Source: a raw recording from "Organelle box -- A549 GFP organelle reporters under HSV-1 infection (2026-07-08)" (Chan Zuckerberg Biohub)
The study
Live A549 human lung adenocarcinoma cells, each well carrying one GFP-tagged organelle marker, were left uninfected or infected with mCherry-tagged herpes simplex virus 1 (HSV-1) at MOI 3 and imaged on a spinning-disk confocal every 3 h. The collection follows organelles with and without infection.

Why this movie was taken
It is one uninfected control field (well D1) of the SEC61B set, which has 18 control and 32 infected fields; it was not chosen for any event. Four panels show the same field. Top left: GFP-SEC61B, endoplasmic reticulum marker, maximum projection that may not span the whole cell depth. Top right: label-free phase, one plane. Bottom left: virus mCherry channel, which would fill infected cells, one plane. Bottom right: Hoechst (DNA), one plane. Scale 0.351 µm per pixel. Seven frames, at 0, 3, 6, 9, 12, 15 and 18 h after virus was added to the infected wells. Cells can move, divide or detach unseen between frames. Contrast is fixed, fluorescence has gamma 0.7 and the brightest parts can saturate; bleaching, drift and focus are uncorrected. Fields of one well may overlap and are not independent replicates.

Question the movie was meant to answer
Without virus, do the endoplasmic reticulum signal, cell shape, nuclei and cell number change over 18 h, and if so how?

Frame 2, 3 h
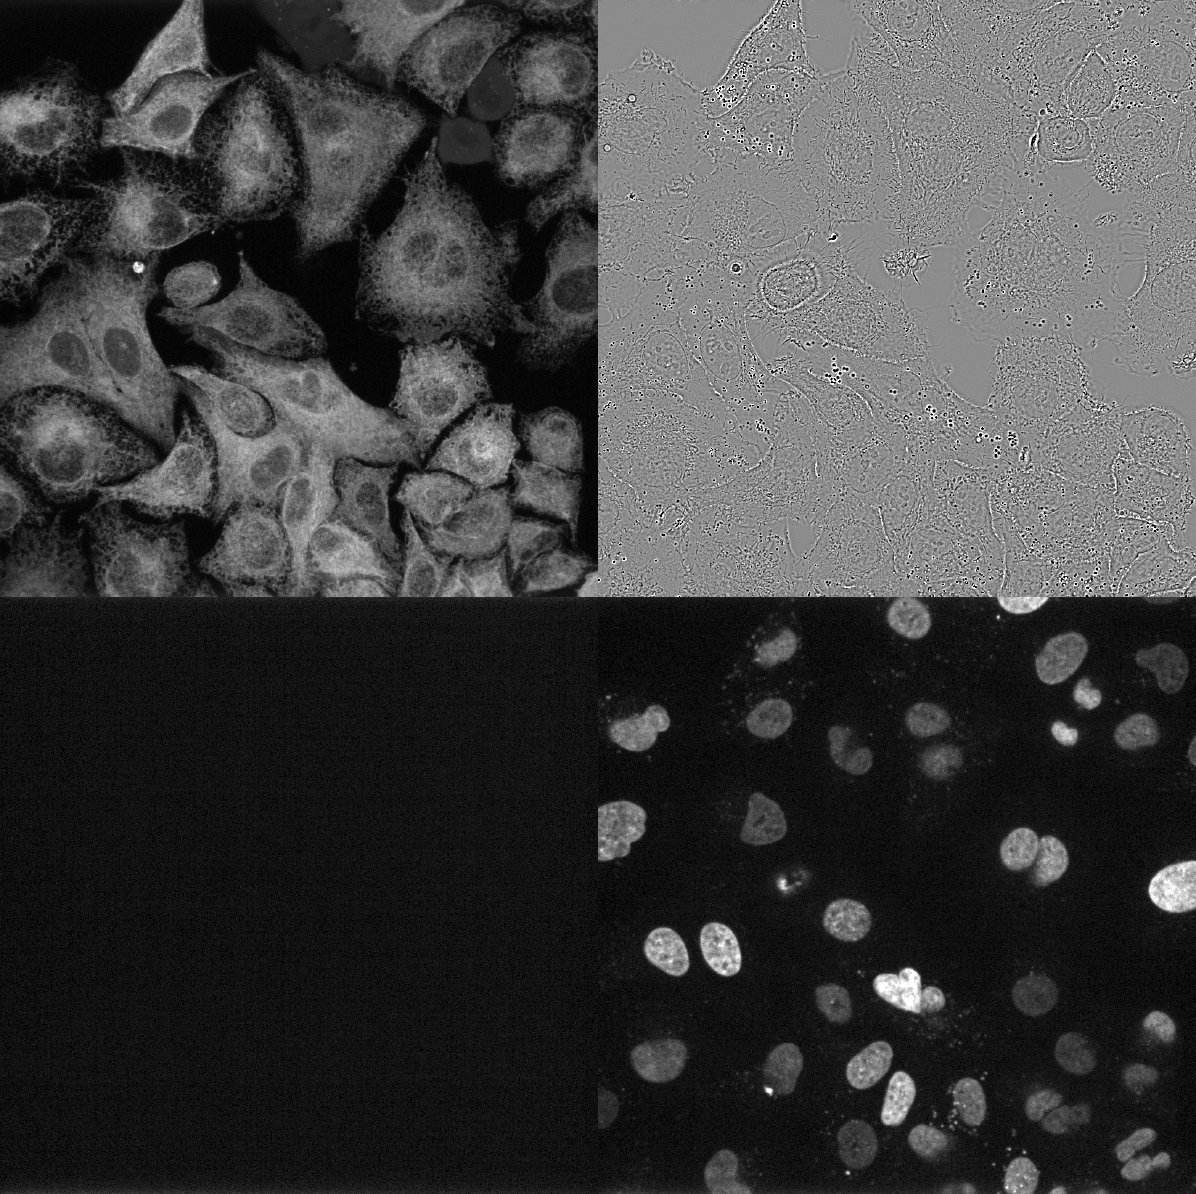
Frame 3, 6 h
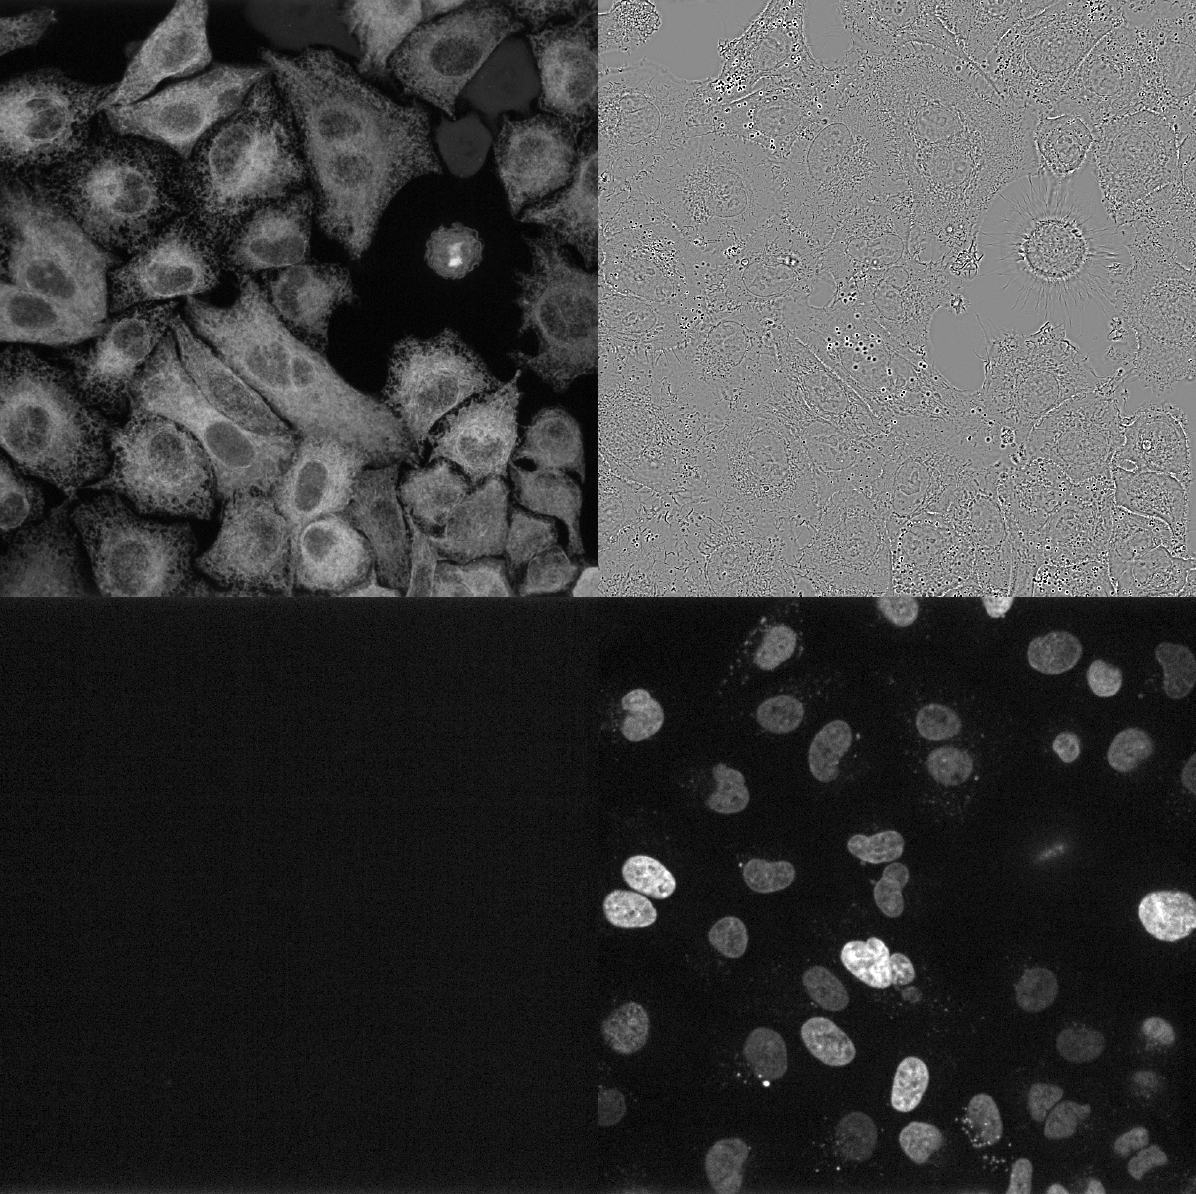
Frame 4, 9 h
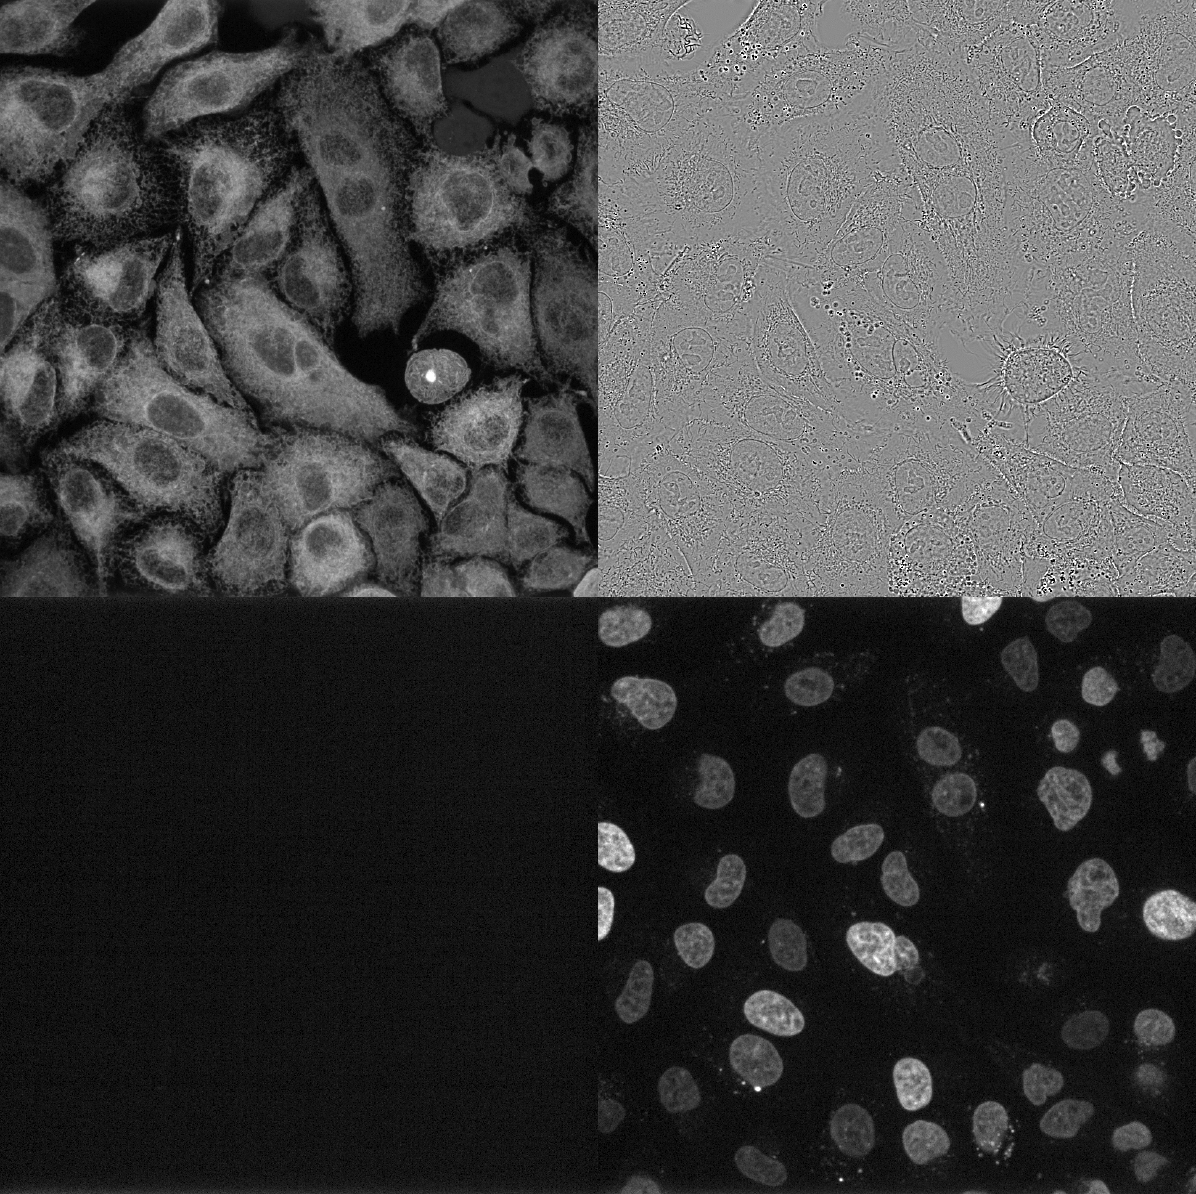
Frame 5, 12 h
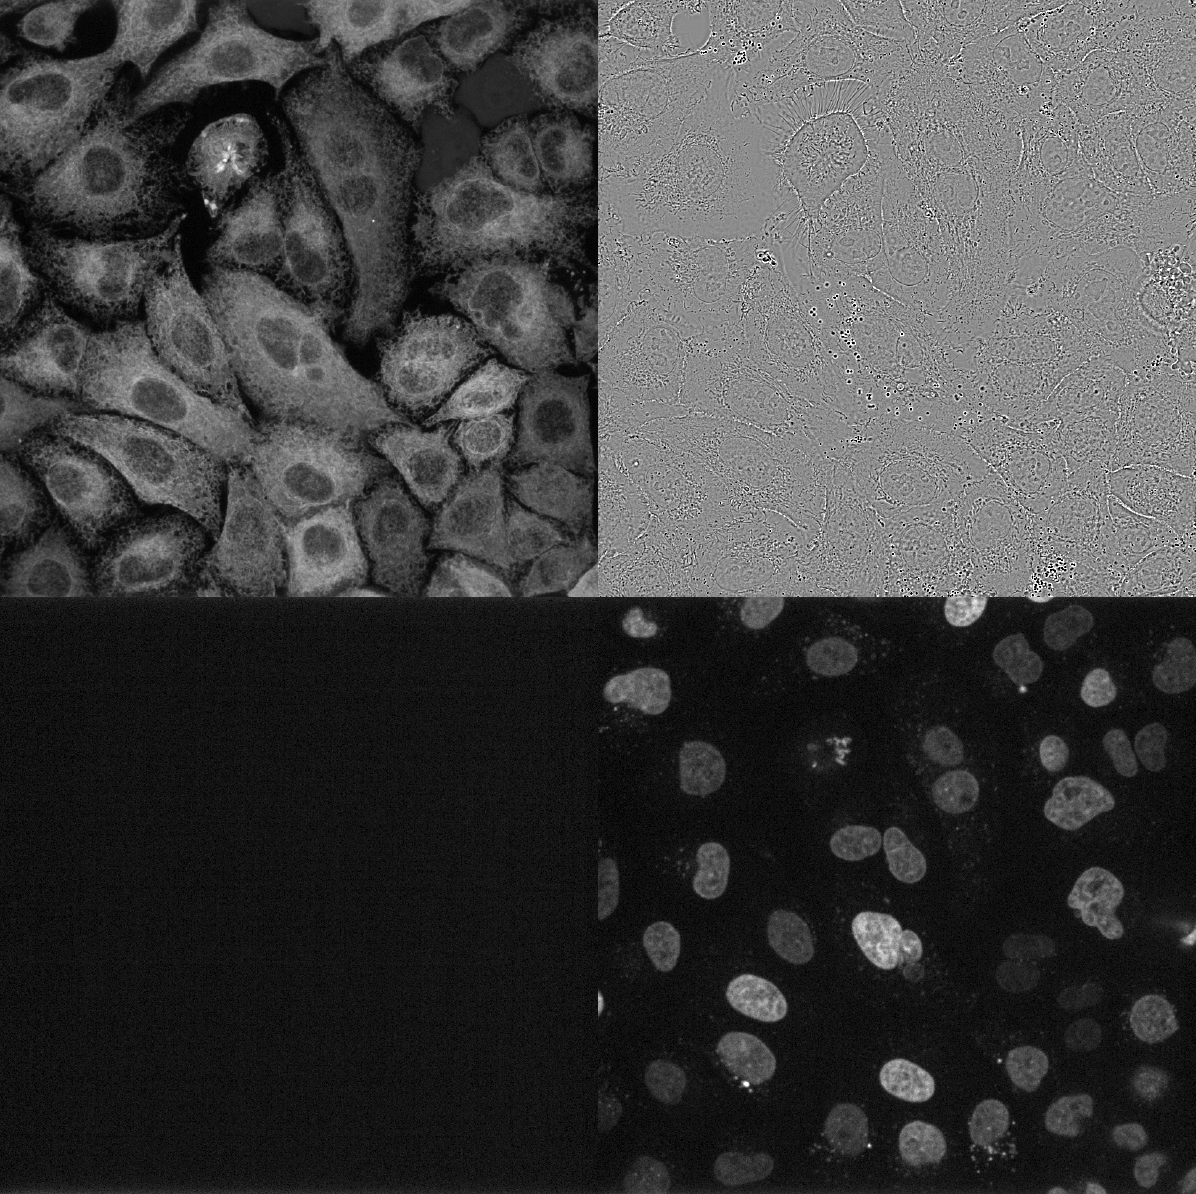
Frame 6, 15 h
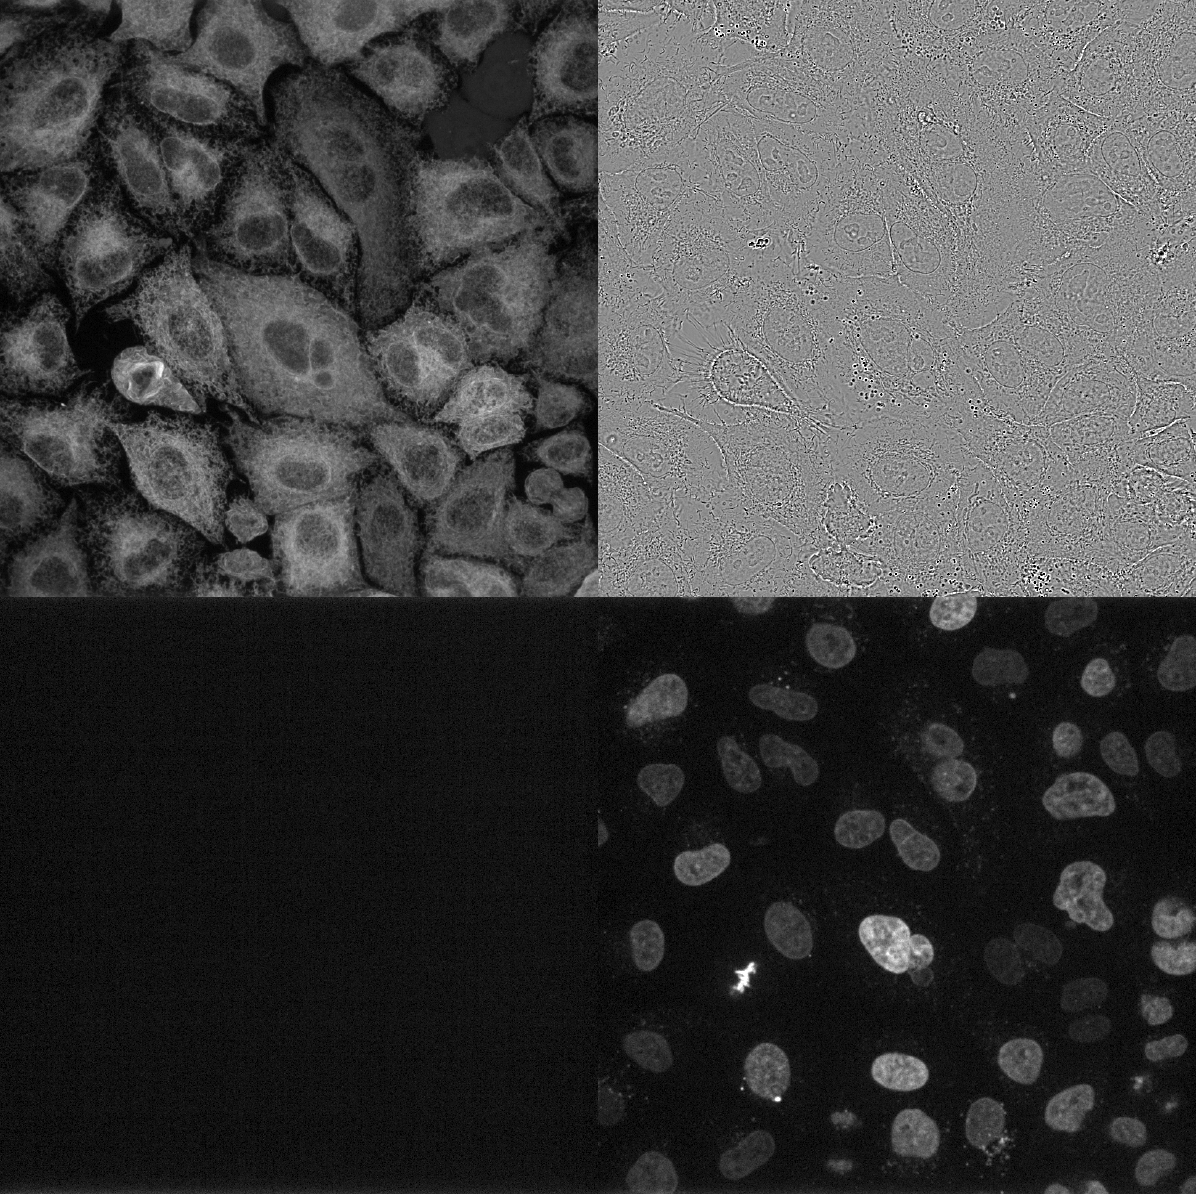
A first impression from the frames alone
Three rounded cells concentrate SEC61B in a bright central focus, while a fourth keeps it around a dark chromosome region. The frames show compact bright SEC61B patches near the middle of three rounded cells: a double patch at 6 h, a single spot at 9 h and radiating streaks between chromosome clumps at 12 h. The 15 h metaphase cell instead has bright membrane bordering a dark region that holds the plate. From other work, mitotic ER is largely excluded from the spindle, so a central focus is unexpected. The foci are gone once the presumed same cells have spread, which argues against a permanent aggregate. Inference: the foci could be ER trapped in or over the spindle, stacked membrane whorls from overexpressed tail-anchored SEC61B, or membrane gathered at spindle poles. At least one of these cells began binucleate and another later holds two nuclei, so a link to abnormal division is worth testing. Projection could place membrane lying above the chromosomes at the centre.

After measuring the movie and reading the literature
Bright membrane patches near chromosomes in dividing cells
In 5 of 15 dividing, uninfected lung cancer cells examined, part of the endoplasmic reticulum appeared as bright patches or streaks near the cell centre, but the flattened images cannot show whether it lay inside, above or below the spindle.

The tests that would decide this, depth of the GFP signal, a spindle marker and a second ER marker, could not be run on these movies. What follows is therefore a confirmed appearance with an unsettled cause.

When a human cell divides, its endoplasmic reticulum (ER) is normally kept out of the spindle. In this uninfected field, 3 of 5 scored mitotic cells instead show bright SEC61B-GFP patches or streaks near the middle (6, 9 and 12 h). Their peaks are 3.8, at least 3.1 and 2.8 times the cell median, with no matching mCherry or phase body. The 15 h cell has dark chromosomes (0.56 of the median), though its border is bright too. In three other control movies, 2 of 10 mitotic cells have central patches, both in field_A_1_8, and every field has patches elsewhere near chromosomes. Two infected movies could not test it.

The effect is less sharp than it looks. Interphase ER is also uneven: by compactness only the 6 h cell exceeds all 524 interphase cell-frames, the 9 h cell (clipped) falls between their 95th and 99th percentiles, and the 12 h cell is barely above the 95th. By plain peak brightness the 9 and 12 h cells are within the interphase range.

Projection alone could have made the patches central. GFP is a maximum projection and Hoechst a single plane, and chromatin of rounded cells can be largely out of that plane. Membrane above, below or at a tilted pole would land in the middle. I favour this, with dense but ordinary mitotic ER, at about 55%. Two measurements go against it: the 6 h foci lie only about 2 µm from an apparently edge-on plate, whereas the one clear pole-like example of six measured cells has lobes nearly 6 µm away; and GFP over chromatin is raised in the 6 and 9 h cells only (1.61 and 1.12), against 0.47-0.92 in the other 13. Reporter-driven stacking (22%) and real ER within the spindle (15%) remain open; a compact spot does persist from 6 to 18 h in one interphase control cell.

No link to abnormal division is shown. By inferred lineage, the binucleate cell gave two mononucleate cells, the 12 h cell two neighbours, and one of three cells, at 9 h, became binucleate; three cells are too few either way.

The nearest paper opened, PMC9066052, used the same marker and shows the ER-free zone and ER-wrapped chromosomes; PMC13337110 reports ER enrichment at poles in HeLa. What is left as new is narrow: compact, central-looking foci in 5 of 15 A549 cells, unresolved in depth. The archive's own GFP stacks could settle that.

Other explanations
1. Reporter-induced membrane stacks or whorls (OSER kind), about 22%. For: compact, clipped 9 h blob; a compact SEC61B spot seen in an interphase cell of field_A_1_3 from 6 to 18 h (followed by eye). Against: no such spot seen in the three cells before or after. Test not run: focus frequency against reporter level. 2. ER truly inside the spindle or wrapping misaligned chromosomes, about 15%. For: 6 h GFP 1.61x over chromatin and foci near the plate; 12 h streaks between chromatin groups. Against: 13 of 15 cells show GFP below median over chromatin; no z, no tubulin. 3. Marker of abnormal division or ploidy, about 5%: 1 of 3 focus cells began binucleate and a different 1 of 3 appears to become binucleate; the 6 h cell appears to give two mononucleate cells with large nuclei and the 12 h cell two neighbours (lineage inferred over 3 h gaps). Three cells cannot support or exclude a link. 4. Autofluorescence, bleed-through or debris, about 3%: no mCherry or phase counterpart; raised Hoechst at 4 of 5 positions is a small point for it, but the 6 h Hoechst forms a plate, not the shape of the foci. No mitotic GFP-dim cell was available as a control.

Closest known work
Nearest opened: PMC9066052 (passages read): live human cells with GFP-Sec61beta; the spindle sits in an ER-free exclusion zone and misaligned chromosomes become ensheathed in layered ER. Same marker and stage; differs in cell lines (RPE-1, HeLa, DLD-1) and in having tubulin, kinetochore mapping and EM; the passages read do not describe compact central foci. PMC13337110 (opened, passages): HeLa; tubular ER proteins gather round mitotic centrosomes, and calnexin's polar enrichment ratio rises in metaphase. Differs in marker and line; calnexin showed no obvious preference in early mitosis. PMC6713755 (abstract only): ER concentrates at spindle poles in Drosophila spermatocytes. PMC10690056 (abstract only): excess polar ER after Rab1 disruption in fly embryos. PMC8430881 (abstract only): OSER from an overexpressed ER membrane domain. Left as new: only the compact, central-looking SEC61B foci in A549, in 5 of 15 cells, unresolved in depth.

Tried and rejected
Raw peak over median does not separate the classes (interphase 95th percentile 3.33, 99th 4.0; the 12 h cell, 2.76, is below the interphase 90th percentile of 3.04, and the 9 h cell, at least 3.14, is below the 95th). Compact excess: 6 of 15 mitotic cells exceed the interphase 95th percentile and 3 of 15 the 99th, but only 1 of those 3 is central; one of the two field_A_1_8 central patches (1.68) is below the 95th. Patch areas in a check merge separate peaks. The 15 cells were picked by eye; cut-off cells and some anaphase or telophase cells were left out and scoring of 'central' was not blind, so no rate is claimed. Pole reading: 1 of 6 cells clear. Infected cells: no mitosis recognised. Searches for mitotic OSER or central ER foci found no match, titles and abstracts only. Corrected from my first draft: the interphase spot is clear for 12 h, not 15 h. No calls remained for further tests.

